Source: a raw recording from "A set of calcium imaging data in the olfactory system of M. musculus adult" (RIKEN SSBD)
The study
In vivo two-photon GCaMP imaging of the adult mouse olfactory system, comparing activity during nasal airflow (natural breathing, artificial sniffing or continuous flow) and during odors at several dilutions.

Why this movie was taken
It is one trial of a series pairing guaiacol 1:1000 or acetophenone 1:100 with periodic or continuous airflow. Here: guaiacol 1:1000, periodic airflow, one artificial sniff per 0.6 s (inferred from file label and signals). Cells are mitral/tufted, probably dendrites in glomeruli (inferred); GCaMP variant not recorded. Both panels show the same 509 x 24 µm strip, 0.66 µm per displayed pixel, enlarged 3x. Top: fluorescence, gray, lightly smoothed. Bottom: dF/F against the mean of 47-52 s, 4 µm blur: black no change, red +30%, yellow +80%, white +150% or more, blue -25%, cyan -50%. 207 frames, 0.106 s apart, each the mean of 3 scans, cover 47.0-68.8 s of a 76 s recording. Odor onset, about 54 s, is inferred from other signals in the series; offset is unknown. No motion or bleaching correction; detector offset not subtracted; no breathing trace. The trial was not chosen for its content and may be uneventful.

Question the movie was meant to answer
Does fluorescence along the strip change with the sniff cycle or around the inferred odor time, and if so where, when and in which direction?

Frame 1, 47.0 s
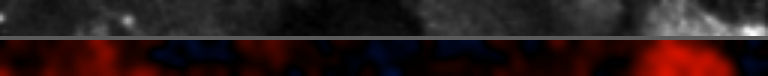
Before the inferred odor onset, one mitral/tufted dendritic domain is already in a raised-calcium state, so this strip of olfactory bulb is not silent while only sniffed air reaches the nose. The strip probably crosses several glomeruli. In each glomerulus, sensory axons expressing one odorant receptor release glutamate onto the apical tufts of mitral and tufted cells, while periglomerular interneurons and presynaptic inhibition limit that drive. Calcium entering the tufts during synaptic input and spiking brightens GCaMP. Other work attributes airflow entrainment of the bulb mainly to olfactory sensory neurons that respond to air pressure [PMC8007577]. The trial asks how guaiacol adds to, or suppresses, a rhythm paced by one artificial sniff every 0.6 s.

The active domain, about 60 µm wide and so roughly glomerulus-sized, lies in the bright neuropil near one end of the strip and stands about 20-25% above its 47-52 s mean. A weaker rise, about 13%, appears near the opposite end, and most tissue between stays near baseline. The very bright structure beside the active domain is not elevated, so resting brightness does not predict activity. Because the reference averages several sniffs, the rise could be one sniff's peak or spontaneous activity; a single frame cannot separate them.

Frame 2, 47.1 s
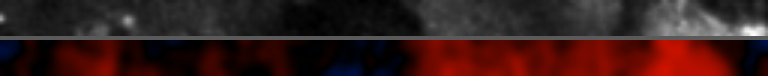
Calcium now rises in a second, larger group of mitral/tufted dendrites, which joins the already active domain within a single 0.1 s step. About 140 µm of neuropil next to that domain goes from near baseline to roughly 10-20% above it, while the first domain stays high and spreads slightly toward it. The new activity stops sharply where the brighter neuropil meets a dim gap. That gap, either a space between glomeruli or a tuft that is dim and quiet at rest, stays flat, as does the very bright structure at the strip's end.

The newly active stretch is wide enough for one large or two neighbouring glomeruli, and its near-simultaneous rise suggests shared input, plausibly sensory axons driven by one artificial sniff. The first domain led, by a delay that one-frame sampling cannot resolve below 0.1 s; other work shows that glomeruli differ in the latency of inhalation-linked input [PMC8059884]. Tissue motion seems less likely because the edges hold position, but a focus shift is not excluded. Sniff locking needs a repeat about 0.6 s later.

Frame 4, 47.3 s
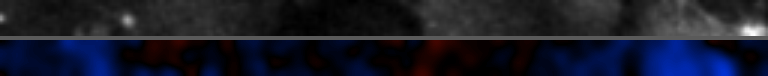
Calcium now falls in the same order in which it rose, so the mitral/tufted dendritic domains appear to go through one brief, staggered wave. The first domain drops from about 22% to about 7% above its mean in one step, while the part of the larger group farther from it reaches its own peak of roughly 20-25% and the nearer part holds near 15%. One step later that group is back near baseline, and the first domain is about 10-15% below it. The weaker domain near the opposite end falls on the early schedule too, so timing does not simply follow distance, as it would in a wave spreading through the tissue.

Sensory drive has probably ended, leaving calcium extrusion and buffering, perhaps aided by interneuron inhibition, to clear the tufts. Falling below a mean that includes several peaks need not mean suppression; it may be the trough of a cycle. The lag, which is within one 0.1 s step, makes a uniform focus shift less likely, but sniff locking still needs the next cycle.

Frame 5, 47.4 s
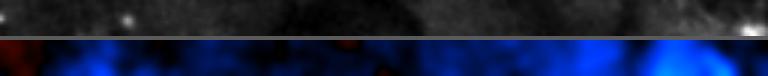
Calcium is now at its low in most of the mitral/tufted dendrites, and the larger group, which began to fall later, bottoms out in the same step as the first domain. The larger group falls from near its mean to roughly 10-25% below, most deeply on the side facing the first domain, which itself sinks further to about 30% below. The graded depth suggests this stretch holds more than one functional unit, perhaps two glomeruli with different drive.

With input probably paused between sniffs, calcium extrusion can outpace entry; interneuron inhibition may speed this. Going from peak to trough in 0.2-0.3 s is fast for many GCaMP variants, so a sniff-linked focus shift could add to the drop, although the very bright structure dips by only 5-7%.

At the strip's opposite end, a narrow patch instead rises from slightly below its mean to about 5% above. It may follow a different sniff phase, but one weak frame cannot establish that.

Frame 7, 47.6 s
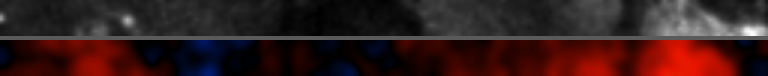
The mitral/tufted dendrites now enter a second calcium cycle, about 0.6 s after the raised state that opened the movie and in the same order. The first domain recovers from about 30% below its mean to near baseline in one step, then climbs to about 25% above, a gain of roughly 70% in fluorescence within 0.2 s. The weaker domain toward the opposite end rises on the same early schedule. The larger group is still low when the first domain has recovered, and only then rises to roughly 5-20% above, most strongly on the side facing that domain, where its trough was deepest.

This repeat supports sniff-locked drive, probably airflow-activated sensory axons releasing glutamate with glomerulus-specific latency and strength. The side with the deepest trough also rising highest suggests a larger swing there, rather than selective inhibition. A patch inward of the opposite-end domain stays below its mean, perhaps lagging. Sniff-linked tissue movement could still contribute, though the very bright structure changes by only a few percent, which argues against a uniform shift.

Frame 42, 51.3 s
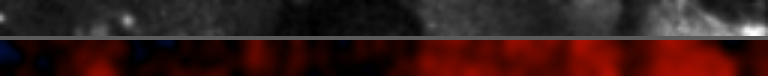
The mitral/tufted dendrites keep the same staggered calcium rhythm about 3.7 s later, still before the inferred odor onset. This is what steady, sniff-paced input would produce, with no adaptation or recruitment: the first domain's swing stays near 50% from the first cycles to these. It goes from roughly 20% above its mean to 30% below and back within about 0.6 s. It recovers one step before the larger group, which is now about 15% up; over many cycles its lead is only about 0.05 s.

The patch inward of the opposite-end domain, about 75 µm wide, is a genuine late responder, as suspected earlier. It stands about 10-12% up after its neighbour has fallen below its mean, and remains low when that neighbour has risen again. The weak patch at the strip's far end does the opposite, repeatedly peaking almost 0.1 s before that neighbour. Glomeruli probably differ in sensory-axon latency or in local inhibition. Such neighbouring phase differences, with the dim gap nearly flat, make a uniform focus shift an unlikely sole cause, though local movement could still contribute. This stable rhythm is the baseline against which to judge guaiacol.

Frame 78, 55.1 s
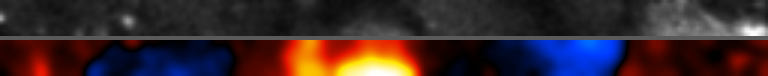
Guaiacol has probably reached the nose, and the strip now splits into excited and suppressed mitral/tufted dendrites, far beyond the earlier rhythm. At 54.6 s a rounded domain inside the dim gap, more than 55 µm wide, jumps within one 0.1 s step, its core passing 150%, and its edge becomes visible. It must be a quiet glomerular tuft, probably fed by guaiacol-sensitive receptors. Neuropil toward the opposite end rises by about 40-110%. The late-responding patch, barely modulated before, gains about 50%. All of this except the gap domain and its narrow neighbour is near or below baseline by 55.1 s, so those two get stronger or longer input. A strip beside the gap had already given one isolated rise of about 20% at 53.1 s, before odor.

The larger group's part facing the first domain stays about 15-30% down through a whole sniff cycle and misses its usual peak, and the rest peaks lower than usual. The first domain instead peaks slightly higher, about 30%, and later. Such selective loss suggests reduced sensory input or lateral inhibition, rather than a focus shift; in other work, suppression in these cells nearly always came with reduced glutamate input [PMC8059884]. The very bright structure has crept up by about 12%, but from near 52 s, so odor did not start that.

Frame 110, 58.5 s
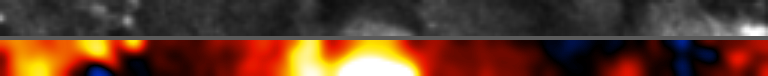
Guaiacol-evoked excitation persists about 4 s after the inferred onset, now with pulses at the sniff interval. The opposite-end tufts swing within one cycle from roughly 15% above baseline to about 140%, so their fall by 55.1 s was a trough rather than the end of a brief response. The gap domain and its narrow neighbour pulse too, but their calcium never returns to baseline, and the gap domain bottoms out one step later. Sustained or overlapping receptor input, or slower calcium clearance, could maintain that floor. The late-responding patch behaves differently: its gain of about 50% at the first odor sniff shrinks to 20%, then 15%, as expected of fast adaptation or feedforward inhibition.

The larger group's suppressed part partly recovers, cycling between about 15% down and near its mean. The first domain peaks above 30% with a raised floor for two sniffs, then loses ground with each sniff until it peaks near its mean, in step with that group. Brief excitation followed by decline fits receptor adaptation, presynaptic inhibition or delayed interneuron inhibition. Near the opposite end two small bodies brighten and one dims, while the bright body among them stays steady, so these are more likely odor-responsive juxtaglomerular cells than a local shift.

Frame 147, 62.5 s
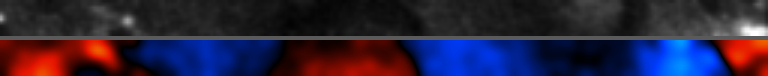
Guaiacol-evoked excitation ends in the gap tuft during these 4 s, leaving a smaller sniff-paced response elsewhere and a depressed first domain. The gap tuft keeps pulsing above 150% until about 60.5 s, then loses most of its floor within about 0.4 s and now pulses only between about 12-20% and 35-45% above baseline. That abrupt end, after ten pulses of steady height, fits odor removal better than receptor adaptation. The opposite-end tufts outlast it, peaking near 80%, 60% and then 40% over the last sniffs and dipping about 10% below baseline between them, as if residual odor were washing out.

The suppressed part of the larger group rebounds to about 20% above its mean in the very first sniffs after the drop, so its suppression was tied to odor delivery. The first domain instead keeps sinking, to roughly 10-30% down, peaking with that group rather than leading it. The bordering bright structure holds a steady 20-30% gain without much pulsing, which suggests slow drift or defocus there. In a repeat of this trial, however, the first domain falls the same way while that structure gains only about 15% at most, so drift alone is unlikely and lost sensory drive or lingering inhibition is more plausible.

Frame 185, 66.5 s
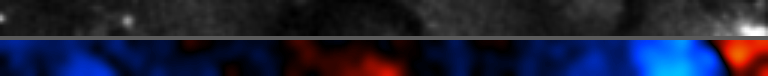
Most of the strip has moved closer to its pre-odor rhythm, while the first domain remains depressed. The gap tuft has sunk from about 35% to 10-20% above baseline with only weak pulsing, so its guaiacol drive has nearly gone. The small remaining elevation could be slow calcium clearance, residual odor or drift.

The opposite-end tufts now swing from about 15% down to 35% up, peaking one to two steps before the larger group, and their pulse is the largest in the strip. In the part nearest the strip's end, peaks shrink to about 20% near 64 s and then grow back to about 35%, from only 5% before odor. A simple washout of lingering guaiacol would not grow again, so this glomerulus may be responding more strongly to airflow after the odor, or recovering from adaptation. The larger group's rebound has faded and all of it cycles together, from about 20-25% down to 5-10% up.

The first domain never reaches its mean, ranging from about 20 to 40% down, yet turns downward about one step before the larger group, hinting that its early timing is returning. Its troughs are now below the pre-odor troughs, so lost sniff drive alone may not explain the deficit; inhibition, or some defocus beside the bright structure, could add to it.

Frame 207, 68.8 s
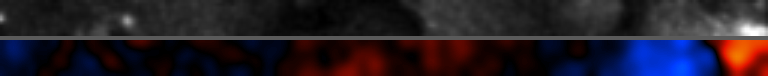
Sniff-paced calcium cycling now dominates, and over these 2.3 s the dendrites change little beyond a further small decline in the gap tuft. That tuft holds about 5-15% above baseline with almost no pulse, so residual odor drive, slow calcium clearance or drift could explain what remains.

The opposite-end tufts still swing most, from about 15% down to 35-40% up, so their enlarged pulses show no sign of fading. They peak one step or more before the larger group, which runs from about 25% down to 10% up, so glomerulus-specific latencies persist. The late-responding patch between the gap and the opposite end now peaks with the larger group instead of after it and only reaches about its mean, hinting at weaker or altered drive compared with before odor.

The first domain remains about 10-40% down, although its swing is growing again as its peaks climb, and it levels off just ahead of the larger group's peak, supporting a partial return of its early timing. Its retained rhythm argues against complete loss of sensory input. The sharp border with the steadily elevated bright structure leaves room for local defocus, but the same deficit develops in a repeat trial where that structure is nearly back to baseline, so much of the loss is probably physiological.

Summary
In each olfactory glomerulus, sensory axons drive mitral/tufted tufts, local interneurons limit that drive, and calcium entry brightens GCaMP. From 47.0 to about 54.5 s, airflow alone paced most tufts every 0.6 s. The first domain and one near the opposite end rose almost together, the larger group followed about 0.05 s later, and a patch inward of the opposite end lagged by about 0.1 s more; the gap tuft stayed quiet.

At 54.6 s the core of the gap tuft jumped past 150% in about one 0.1 s step, and the opposite-end tufts rose too. Ten pulses in the gap tuft rode on a raised floor, then it dropped sharply near 60.6 s and decayed over seconds. This suggests about 6 s of guaiacol delivery, with odor removal likelier than adaptation. The late patch responded strongly only to the first odor sniff. Part of the larger group lost its peaks from the first odor sniff, recovered partly, and rebounded as soon as the odor response ended. The first domain was briefly boosted for about two sniffs, then declined to a lasting deficit. By 68.8 s cycling resembled the pre-odor rhythm except for that deficit, enlarged pulses in the opposite-end tufts and a small residual gap-tuft elevation.

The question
The movie answers clearly for excitation and, with a repeat trial, fairly well for decreases. Fluorescence changes with the sniff cycle: the first domain swings by about 50% of its mean and the larger group by 30-40% at a 0.6 s period (47.0-54.5 s). Around the inferred odor time, the gap and opposite-end tufts increase strongly (54.6-60.6 s) with pulses at the same interval. The larger group's loss is reversible and tied to odor. The first domain's deficit (about 57 s to the end) borders a steady gain that looks like defocus and began near 52 s, before odor; but the repeat trial shows the same deficit with little of that gain, so it is probably mostly neural. Trials without a pre-odor rhythm also show pulsed odor responses, so the odor itself may arrive in pulses. Without a breathing trace or odor record, sniff phase and guaiacol causation remain inferred.

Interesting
First, the gap tuft barely follows airflow yet gives one of the strongest odor responses, while the first domain follows airflow best and gains only briefly from odor before losing its drive. Mechanical and guaiacol sensitivity may therefore differ between receptors without excluding each other. A companion trial with the same odor map but no airflow rhythm (its label names acetophenone and periodic flow, which its signals contradict) raises the first domain by about 40% through most of the odor, so the decline may depend on combining airflow with odor. I am fairly sure of the contrast, less of its cause. Varying flow and odor dilution while imaging sensory axon terminals would test it.

Second, the gap tuft keeps a raised floor between pulses of nearly constant height, then falls steeply at about 60.6 s but remains slightly elevated for seconds. Overlapping receptor input could build the floor, and residual odor or slow calcium clearance could leave the tail. The opposite-end tufts instead shrink to about 20% peaks by 64 s and then grow again to 35-40%, from 5% before odor at the strip's end, which washout alone does not explain. A photoionization odor trace with glutamate imaging would separate these.

Third, part of the larger group misses its sniff peak while other tufts are excited, then rebounds at odor end. Lateral or presynaptic inhibition is plausible, but other work found that suppression in these cells nearly always accompanies reduced glutamate input [PMC8059884], which favours a loss at the sensory axon. Confidence in the suppression is high because the repeat trial matches; confidence in its mechanism is low. Imaging glutamate and calcium in the same tuft, then silencing periglomerular or short-axon cells, would test it.

